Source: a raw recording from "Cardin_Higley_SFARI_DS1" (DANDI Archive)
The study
MeCP2 regulates gene expression; its loss causes Rett syndrome and its excess MECP2 duplication syndrome. Widefield calcium imaging compared large-scale neocortical activity in awake, head-fixed control, MeCP2 knock-down and MeCP2 overexpression mice.

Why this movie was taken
It is one of many recordings for that comparison, not chosen for its content. Female mouse 114, CRISPR MeCP2 knock-down. Dorsal neocortex, both hemispheres from above; the view may be rotated or mirrored. GCaMP brightens with pooled neural activity; each pixel pools many cells. The authors corrected for blood-flow effects, but changes along the midline and rear veins are likely residual blood signal; mottling is noise. Left: fluorescence, fixed contrast. Right: dF/F against each pixel's mean in this clip, smoothed, -2.7% (black) to +3.9% (white), so steady differences are removed. The clip is an excerpt: 200 frames, 0 to 59.7 s, each averaging 3 raw frames (10 Hz), about 0.3 s apart. Lines were subsampled and interpolated; no motion or bleaching correction was added. No scale or stimulus is recorded. Wheel speed (2 s means) is mostly 23 to 51 cm/s, with a dip to 10 at 42-44 s; face movement is 33 to 46 on a 0-100 session scale.

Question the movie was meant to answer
Does cortical fluorescence change over the minute, where, how alike are the hemispheres, and does any change accompany running or face movement?

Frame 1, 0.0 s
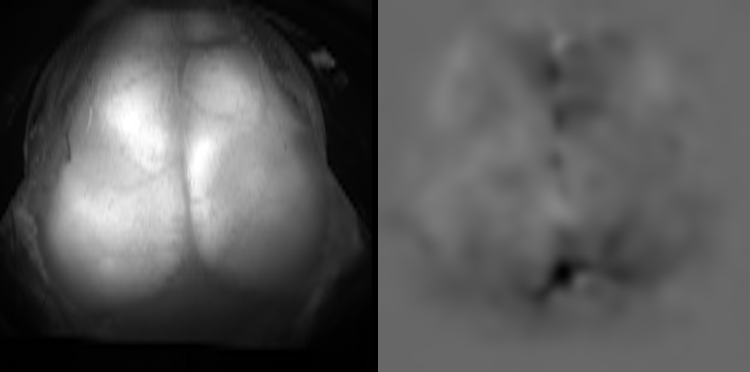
The dorsal neocortex of an awake, running mouse is being filmed through GCaMP, which brightens as calcium enters active neurons, so each pixel pools the activity of many cells and their processes. The two hemispheres flank the midline sinus, with frontal and motor areas probably toward the narrow end and visual and retrosplenial areas toward the broad rear. Callosal axons and shared thalamic and neuromodulatory input normally make matching areas rise and fall together, and in other mice running and facial movement raise activity widely. MeCP2 binds methylated DNA and tunes gene expression in neurons; here it is knocked down, and the recording asks how cortex-wide activity behaves, though one animal cannot show what the loss does.

At this moment the cortex sits close to its own average for the minute, with most of both hemispheres near zero dF/F and only faint, roughly paired elevations in the lateral frontal cortex. The mouse is already running, so near-average activity here does not mean rest. The strongest dip lies at the rear midline where large veins meet, and is more likely residual blood signal than silenced neurons. The uneven raw brightness probably reflects indicator expression, illumination and vessels, and does not by itself map activity.

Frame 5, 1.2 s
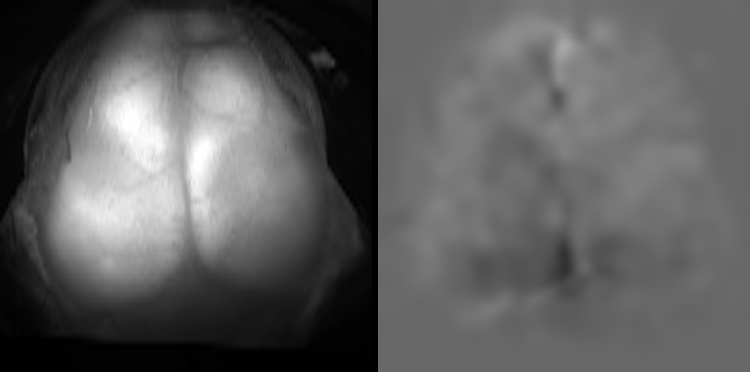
The cortex makes a brief shared dip and recovers within this second. Both hemispheres fall together by about 0.9% at 0.6 to 0.9 s, frontal and medial areas most and lateral areas least. Frontal and lateral areas are back at average or just above by 1.2 s, while the rear cortex, probably visual and retrosplenial, ends close to average on both sides. A paired shift like this could reflect common thalamic, callosal or neuromodulatory drive easing and returning, but residual blood signal could also produce it.

By far the deepest change is along the frontal midline, which appears within one frame and is largely gone 0.6 s later. It is centred on the sinus and spreads into the frontal cortex beside it, which falls about 1.2%, and the rear sinus is dark too. A change strongest over the veins suggests blood absorption that the correction missed, perhaps on top of a weaker neuronal dip. The mouse keeps running, and speed averaged over 2 s cannot link so brief a swing to a stride or facial movement.

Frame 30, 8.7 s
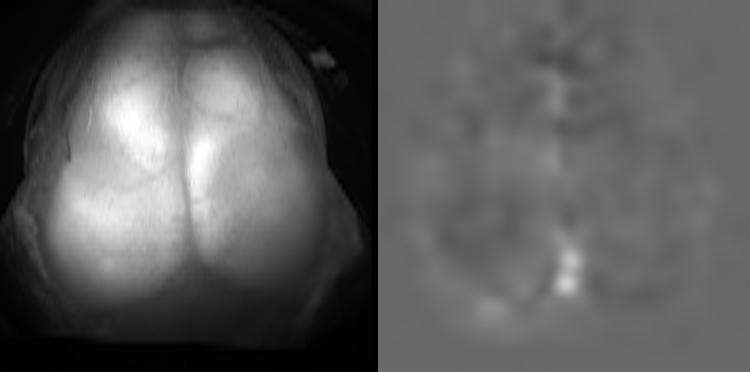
The neurons show no sustained cortex-wide event while the mouse keeps running. Both hemispheres stay within a weak, shared range around their average. Frontal cortex is raised by nearly 1% on both sides at about 4.8 s, and rear and medial cortex sink nearly 1% at 6.0 s. The whole dorsal cortex then rises by about 0.7% near 7 s, dips by 0.5% at 8.1 s, and is back at average by 8.7 s. Common arousal or thalamic drive could produce such paired drifts, since they last several frames and exceed the usual change between neighbouring frames.

The large change is at the rear midline, where the sagittal and transverse sinuses probably meet. The signal there drops deepest near 4.8 s, with dark arms running outward along the rear margin, fades by 7.5 s and is above average at 8.7 s. This vein-like shape and reversal of sign strengthen the earlier blood-signal reading: changing haemoglobin absorption probably escaped correction. Retrosplenial cortex beside the sinus follows it loosely and more weakly, so venous light or shared blood volume probably tints the rear cortical signal too.

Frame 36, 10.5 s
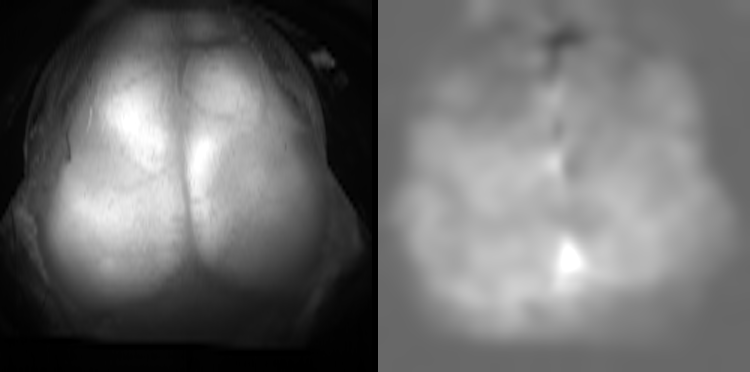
Activity probably rises across much of both hemispheres, the first strong shared rise of the clip, although a vascular signal is mixed into its onset. The cortex stays near its average until 9.6 s. At 9.9 s the rear sinus brightens and medial and rear cortex begin to rise with it. By 10.2 s middle, lateral and rear areas are up together while the frontal midline and nearby frontal cortex darken, and the sinus junction and its side arms are the brightest structures. The fine vessel pattern hardly moves, so vein-shaped brightening with opposite signs front and rear suggests displaced venous blood rather than sideways brain movement.

By 10.5 s the sinus brightness has narrowed, yet the cortical rise grows from about 0.9% to 1.5% and becomes patchier, and most of the frontal dip has eased. That separation favours some neuronal component, perhaps from shared arousal or thalamic drive reaching probable somatosensory and visual areas, with frontal areas joining less. It is not proof, because blood in smaller cortical vessels could follow the sinus in the same order. The mouse was already running, so running onset does not explain it; a brief facial movement or change of gait could, but the 2 s averages cannot show it.

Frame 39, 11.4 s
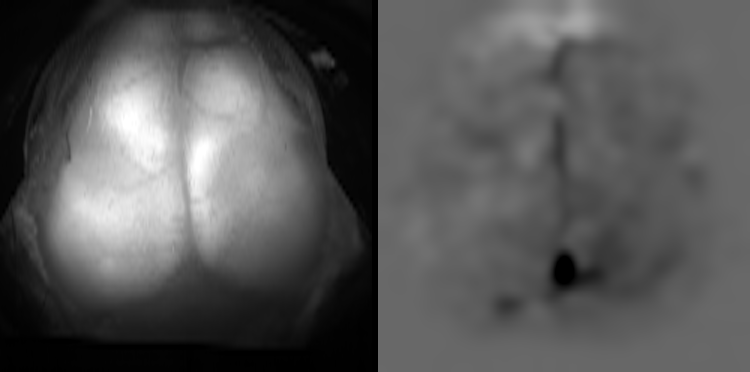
The broad rise proves brief: both hemispheres peak together at about 1.7%, now including frontal cortex, at 10.8 s, fall more than halfway back by 11.1 s, and sit near or slightly below their average at 11.4 s. If neurons drove it, this was a short, shared burst, perhaps from arousal or thalamic input, that ended as drive stopped and calcium was cleared, rather than a lasting change of state. The mouse keeps running, so the burst does not track sustained locomotion.

The cortex peaks about 0.6 s after the rear sinus first reached its brightest, as a neuronal or small-vessel component riding on a venous surge might. The sinus junction then limits that reading. It is still bright at 10.8 s, loses its brightness as the cortex falls, and is deeply dark at 11.4 s, when the frontal tip brightens on both sides. This reverses the earlier front-to-rear pattern, as venous blood moving out and back could. A neuronal component remains possible, but its size is uncertain.

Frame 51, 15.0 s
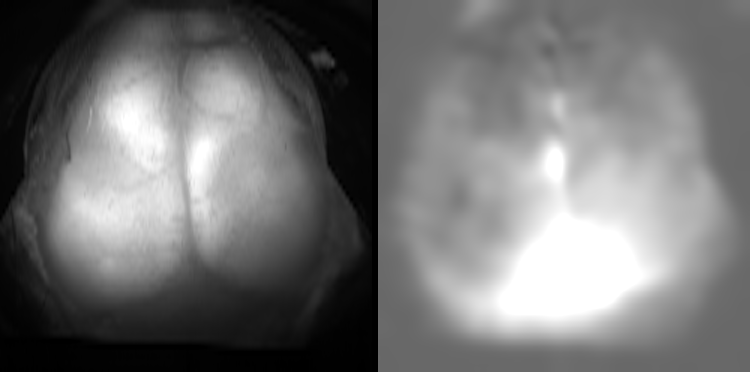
For about three seconds the neurons stay in the quiet, near-average state seen earlier: both hemispheres drift weakly while only the rear sinus and its side arms keep darkening and fading. The sinus and its arms turn bright at 14.7 s, and by 15.0 s the rear cortex has jumped past the top of the dF/F range on both sides of the midline, with a weaker rise along the lateral cortex, further forward in one hemisphere, and little in medial frontal cortex.

A synchronous burst in retrosplenial and visual neurons could rise this fast, but it should stay within cortex. This rise fills the sinus, which had just been dark, and spills past the rear cortical margin into dim tissue more strongly than it raises most of the cortex. Fixed structures around the brain stay still and the fine vessels barely shift, so head movement or sideways brain movement is too small to explain it. Displaced venous blood, or the brain rising or tilting toward the window, therefore probably explains much of the change. Some neuronal activity may lie beneath, but its size cannot be read here. The mouse was already running, so running onset is not the cause.

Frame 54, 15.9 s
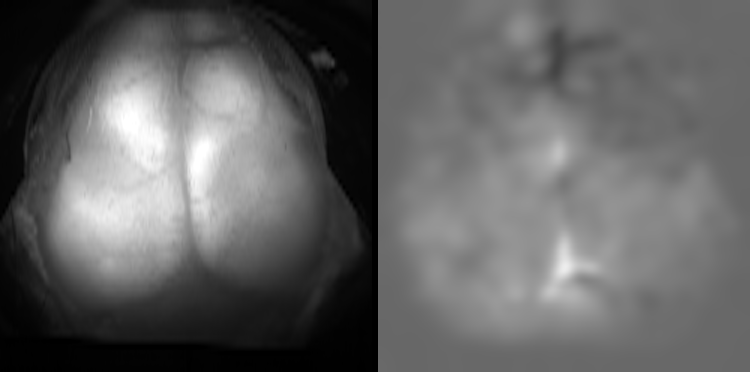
The surge peaks and falls away within this interval, too fast to mark a lasting change in cortical state. At 15.3 s it has pushed forward along the midline, passing the top of the range over medial cortex in both hemispheres, while lateral cortex rises by about 2% and the cortex as a whole by 2.3%. By 15.6 s the brightest signal has shrunk to the rear sinus and its arms and the frontal midline has darkened, but middle and rear cortex on both sides are still up by nearly 2%. By 15.9 s the cortical average is down to about 0.6%.

The cortical signal roughly halves every 0.3 s. Neurons in retrosplenial and neighbouring medial cortex could fire together and then stop, and a fast GCaMP could follow such a fall, whereas a slow one would leave a longer tail; the indicator variant is not stated. The venous peak is the least neuronal part: it fills the sinus and passes the cortical margin. The paired elevation left at 15.6 s, as large as the rise at 10.5 s, is the likeliest neuronal part, perhaps from arousal, though it too may be blood signal in smaller vessels.

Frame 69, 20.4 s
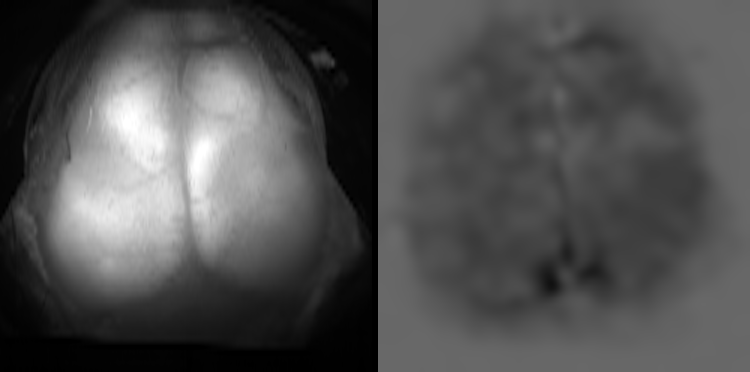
Both hemispheres drop together below their average by 20.4 s, an unusually even shared decrease of about 0.9%. The weak elevation left by the surge is still present at 16.8 s, then the cortex hovers near average, dipping slightly at 17.4 to 17.7 s and rising by about 0.5% at 18.3 to 18.6 s. It is slightly low again at 19.8 s and clearly lower 0.6 s later, from frontal to rear cortex, with lateral cortex deepest in one hemisphere.

Neurons across many areas could be losing a common thalamic or arousal-related drive. The dip is weaker behind the cortex than within it, the opposite of the surge, and the sinus junction, which has flipped repeatedly between bright and dark, is only a little darker than the cortex around it. Both points make this fall less venous than earlier ones, although haemoglobin absorption in the tissue could still contribute. The mouse is still running, so stopping does not explain the fall; whether it lasts will help show if this is more than another brief swing.

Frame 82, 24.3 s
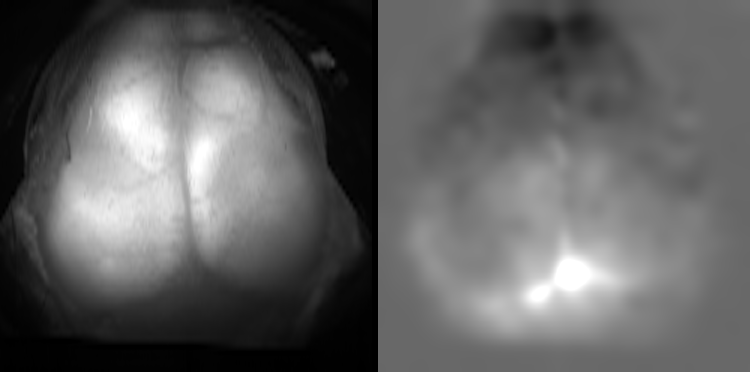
The even dip lasts about a second before a second, sharper fall follows at 22.5 s. At 21.0 s both hemispheres are still low, with the deepest part now in the opposite hemisphere to before; frontal cortex recovers by 21.6 s, ahead of middle and rear cortex. At 22.2 s the frontal midline darkens, and by 22.5 s both hemispheres are down about 1.2%, with the frontal midline at the bottom of the range and the rear sinus and its arms nearly as dark. The cortex is back at average by 22.8 s. The first dip suits a brief loss of common arousal or thalamic drive, with frontal circuits recovering first. The second comes and goes within 0.6 s and is deepest over the veins, so blood absorption probably explains more of it. Running continues.

At 24.3 s middle and rear cortex rise on both sides while the frontal tip darkens. The sinus junction, deeply dark 0.6 s earlier, passes the top of the range. This resembles the onset at 10.2 s, and the dark-to-bright sinus flip also preceded the 15.0 s surge. Such recurrence favours a venous blood shift along the front-to-rear axis. The milder paired rise in probable retrosplenial, visual and somatosensory cortex may include neuronal activity, but cannot be separated here.

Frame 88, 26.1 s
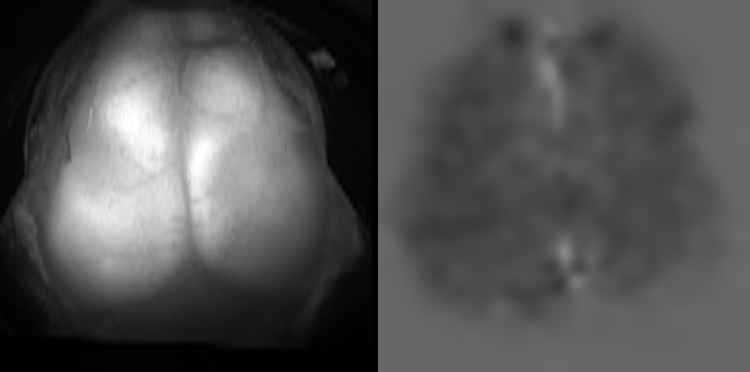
The cortex passes from a rear-weighted surge to a shared fall below average in about 1.5 s. At 24.6 s the sinus junction, its arms and adjoining rear cortex exceed the top of the range, and by 24.9 s the brightest signal has shrunk back to the veins. This repeats the 15.0 s surge, and the vessels again barely move sideways, so displaced venous blood remains the best explanation for the peak.

What follows is more evenly cortical. At 25.2 s both hemispheres, frontal areas included, are raised by about 1.1%, their highest in this event and 0.6 s after the rear peak, the same order as at 10.2 to 10.8 s. The midline sinus and a frontal vein are brighter still. The rise fades by 25.8 s, and by 26.1 s both hemispheres are low by about 0.8%, almost uniformly. Unlike in most earlier dips, the midline sinus stays at its average, which makes shared loss of arousal or thalamic drive more plausible. Delayed blood inflow into the tissue, which absorbs light, could still contribute if incompletely corrected. Running continues.

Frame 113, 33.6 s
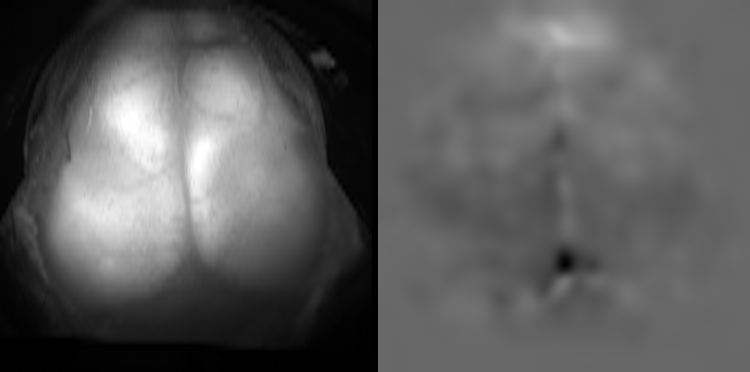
The cortex swings below and above its average every second or two, then takes the deepest fall so far. The low state deepens to about -1.0% at 26.4 s, is gone by 27.3 s, returns at 27.9 to 28.5 s with one hemisphere deeper toward the rear, dips again at 30.0 to 30.3 s, and gives way to a mild shared rise at 31.2 s. The midline sinus is bright in the raised moments and dark at 30.3 s, so blood volume probably contributes there. At 26.4 s it stays near average while both hemispheres are low, and that dip remains the better candidate for lost arousal or thalamic drive.

At 32.4 s both hemispheres drop together by about 1.6%, with the sinus, adjoining medial cortex and rear cortex below the dF/F range while the frontal tip brightens. Strong inhibition or lost drive could lower calcium widely, but this is nearly the 15.0 s surge with its sign reversed, again spreading past the rear margin. A venous blood shift is likelier. Most cortex is near average by 33.6 s, so neurons show no lasting silencing, and running continues.

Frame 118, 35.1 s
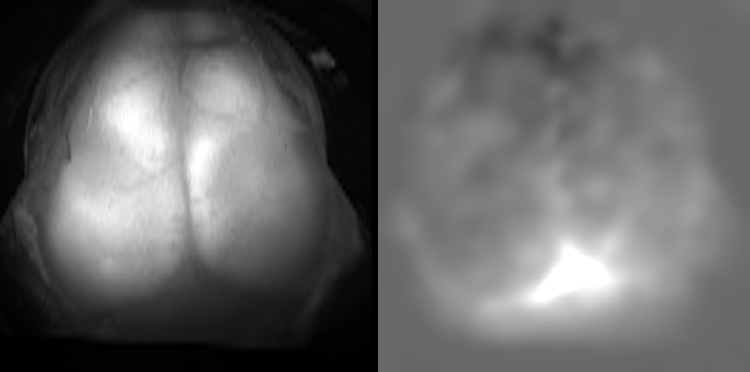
The neurons stay near their average for just over a second, and then another rear-weighted surge begins in the veins. Middle and lateral cortex hold close to zero on both sides until 34.8 s, while the sinus junction turns from deeply dark at 33.9 s to bright, with brightness extending along the midline. At 35.1 s the junction and adjoining rear cortex exceed the top of the range, the frontal tip darkens, and both hemispheres rise by about 0.7% on average.

The sinus brightens several frames before the cortex. Blood changes normally follow local neuronal activity, so this order argues against the sinus signal being a response to the cortical rise. The spill past the rear margin again favours a blood shift, perhaps from a brief postural or straining movement, and the side-by-side bright and dark spots at 34.5 s suggest that the vessels shift slightly with it. The paired rise in probable somatosensory and visual cortex could include arousal-driven activity, but remains inseparable. Sustained running does not explain the sudden onset.

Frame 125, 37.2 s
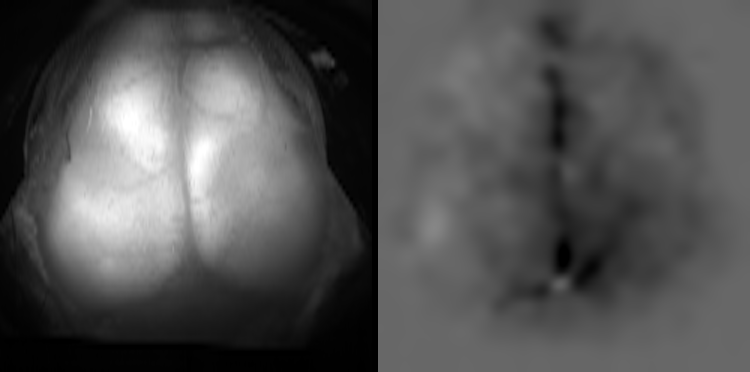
Middle and lateral cortex return to near average soon after the surge, while the veins and the rear cortex beside them keep changing. The mild paired rise in middle cortex is gone by about 35.4 s and in lateral cortex by 35.7 s, yet the sinus junction shrinks, brightens again at 36.0 s along with the midline, and fades by 36.6 s. During that second brightening medial and rear cortex rise with the sinus, by up to 1% and more in one hemisphere, while middle cortex stays flat or slightly low. A change that weakens with distance from the vein suits venous blood better than a cortex-wide neuronal drive.

After a near-average moment at 36.9 s, the midline sinus and its rear arms darken within 0.3 s. Front and rear now share one sign, unlike in the surge, which suits a brief rise in venous blood absorbing more light, perhaps from straining or a pressure change. The small bright spot left at the junction suggests some vessel displacement too. Adjoining medial cortex is low by 1 to 1.4%, and rear cortex more in one hemisphere, while a lateral patch in the other is faintly raised; this could be local activity, but one frame cannot establish it. Running continues.

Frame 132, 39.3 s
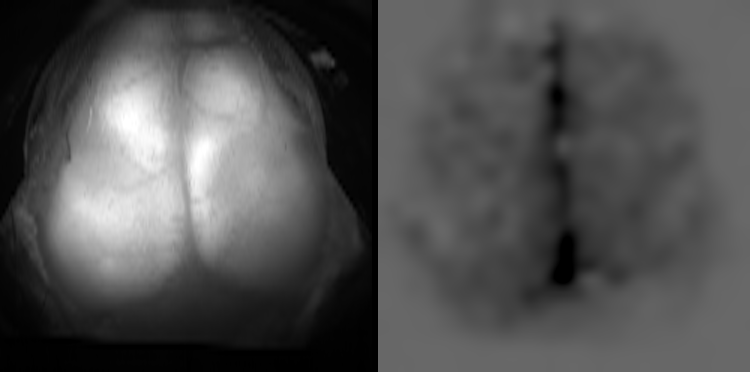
Both hemispheres swing together from a mild rise to a shared fall in 0.6 s, with the veins changing in step. The midline darkening is mostly gone by 37.5 s and cortex stays near average, apart from a frontal midline dip at 38.4 s. At 38.7 s cortex is faintly raised almost evenly on both sides, frontal areas included; by 39.3 s it is low across the cortical outline, while the whole midline sinus darkens and its rear junction falls below the range.

Neurons could be gaining and losing a common arousal or thalamic drive, but the sinus is deepest and changes in the same frame. Neurally driven blood responses usually lag by about a second, so a pressure-related rise in blood absorption or brain movement fits the sinus better and may lower the cortical signal too. The lateral patch seen at 37.2 s fades, then faintly reappears at 38.4 s, still too weak to call local activity. Running continues throughout.

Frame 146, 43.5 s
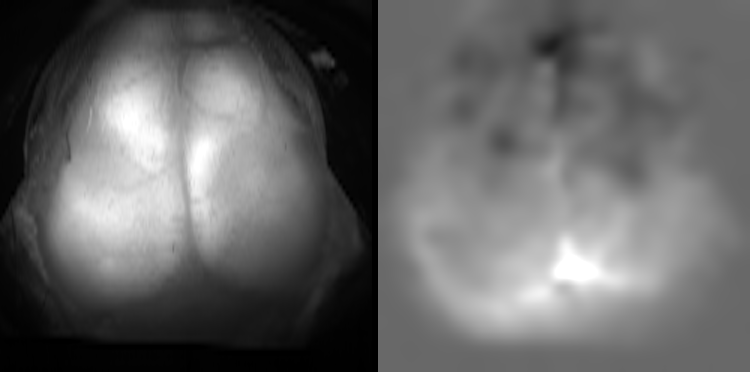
Frontal and medial cortical neurons probably lose activity for about 1.5 s as the mouse slows, the first change here to coincide with a clear running change. Cortex recovers from the shared fall by about 40.5 s. At 41.7 s the frontal midline darkens and the rear sinus brightens. By 42.3 to 42.9 s a deep dip covers frontal and medial cortex, with mirror-image patches on both sides, probably over motor and limb somatosensory areas, and it is deepest at 43.2 s, about 2% down, while lateral cortex is largely spared. By 43.5 s most of it has lifted and rear and lateral cortex are raised on both sides.

Less limb movement could withdraw motor and sensory drive from these areas. Wheel speed averages 10 cm/s and face movement falls to 33, both the lowest of the minute, across 42-44 s; the first darkening precedes that window by one frame, so the exact order is unknown. In another minute recorded from this mouse, the same paired patches darken at full stops, which supports a real link with stopping. The saturated frontal midline, opposite-signed rear sinus and spill past both cortical margins show that blood signal, or the brain tilting as posture changes, is mixed in.

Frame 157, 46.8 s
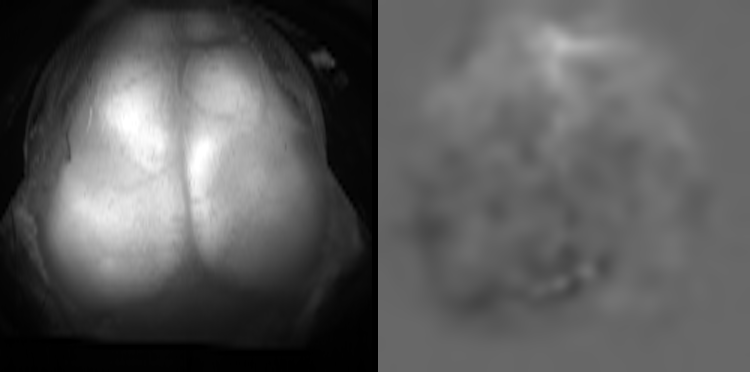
The mouse probably shifts venous blood as it picks up speed again, and its cortical neurons show no lasting change afterwards. The rear and lateral rise at 43.5 s becomes a full rear-weighted surge, the longest of the clip. By 43.8 s the rear sinus and adjoining cortex exceed the dF/F range. At 44.1 s the frontal tip drops below the range and the cortical rise weakens, and at 44.4 s the surge returns, with both hemispheres up about 2% on average and frontal cortex joining. By 44.7 s the extremes have shrunk towards the sinus junction and the Y-shaped frontal veins, and by 45.0 s most cortex is near average.

Resumed running could raise somatosensory and visual activity, and the wide rise at 44.4 s is where that would fit best, but earlier surges came without a comparable slowing, and the signal again fills the sinus and passes the rear margin. The vessels shift sideways too little to explain it; paired bright and dark edges along the sinus at 45.6 s fit such small displacements. By 46.8 s middle and rear cortex are slightly low and the frontal veins bright, a weak reversal of the surge pattern.

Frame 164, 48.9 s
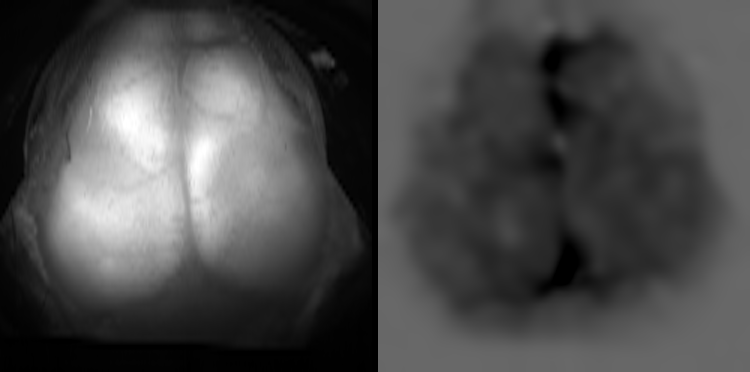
Both hemispheres fall together in one of the most even shared decreases so far, by roughly 1 to 1.5%. The weak frontal brightening, strongest along the veins, lasts until 47.4 s, and most cortex is near average at 48.0 s. At 48.3 s the sinus junction turns deeply dark while the cortex is only slightly low. By 48.6 s both hemispheres and the whole midline darken, and at 48.9 s the fall has deepened from frontal to rear cortex, with long stretches of the sinus below the range.

Neurons could be losing a common thalamic or arousal drive, since the fall lacks the surges' opposite signs front and rear and is roughly halved in the dim tissue at each side of the cortex. But the rear sinus leads and the veins are deepest, so more blood absorbing light, incompletely corrected, explains at least part, and scattered light would carry either signal past the cortical edge. Resumed running could have dilated vessels, as in other mice, or straining could have raised venous pressure. The isolated bright midline spot suggests slight displacement too. Running continues, so stopping is not the cause.

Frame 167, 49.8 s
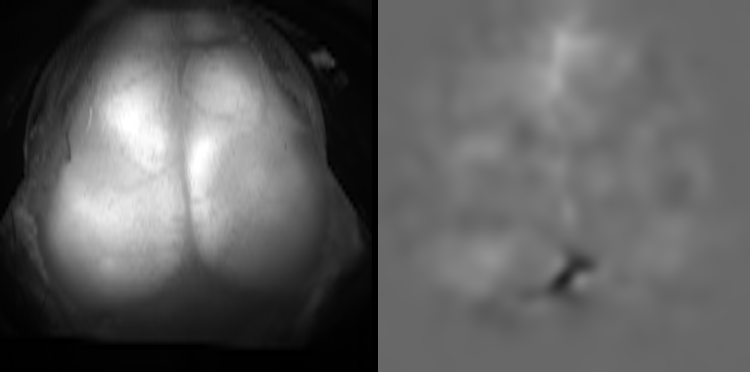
The shared fall ends within about a second, so the cortex has not entered a lasting low-activity state. The frontal and middle midline sinus recovers first: by 49.2 s more than half of its darkening has gone, while both hemispheres have regained less than a third of theirs. Cortex then returns close to average at 49.5 s and is faintly, patchily raised on both sides at 49.8 s, most clearly beside the frontal midline.

Because cortex stays low after much of the sinus has cleared, light spreading from the sinus cannot account for the whole dip. Neurons could have briefly lost and regained shared arousal or thalamic drive. Yet the rear sinus led the fall and the midline led the recovery, as a passing rise in venous pressure might if it reached the smaller cortical vessels slightly later. The rear junction then goes its own way, darkening again at 49.5 s as cortex recovers, with a bright edge at 49.8 s that suggests slight vessel displacement. Running continues through the recovery.

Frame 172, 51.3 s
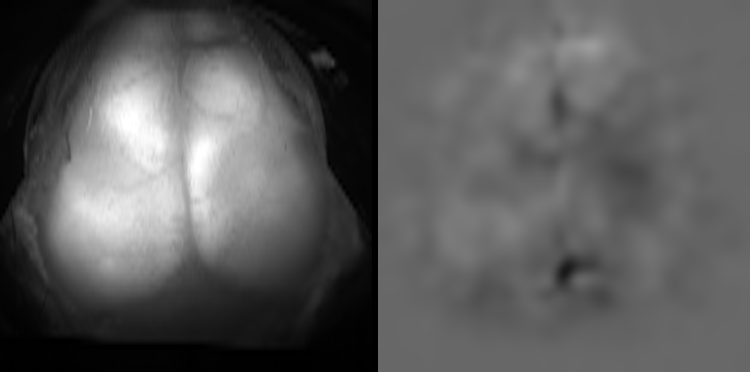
Both hemispheres fall together again, about as deeply as at 48.9 s, and recover by 51.3 s, so this is a second brief swing rather than a lasting loss of activity. Cortex is near or slightly above average at 50.1 s. At 50.4 s the midline sinus darkens and both hemispheres dip by about 0.8%, and by 50.7 s all cortical areas are low by about 1.5% on average, with the frontal midline far below the range.

The mouse runs at only 23 cm/s on average across 50-52 s, about half its speed just before, so reduced limb movement could have withdrawn some motor and sensory drive. At 51.0 s, when the rear junction has eased and shows a small bright spot, roughly paired darker patches remain in middle cortex, near those that darkened during the 42-44 s slowing. That favours a local neuronal low there. The fall also covers lateral and rear cortex, is deepest over the frontal sinus and reaches dim tissue in front of the cortex, so a passing rise in blood absorption, perhaps from a change of posture, probably explains much of it. The patches largely fade by 51.3 s.

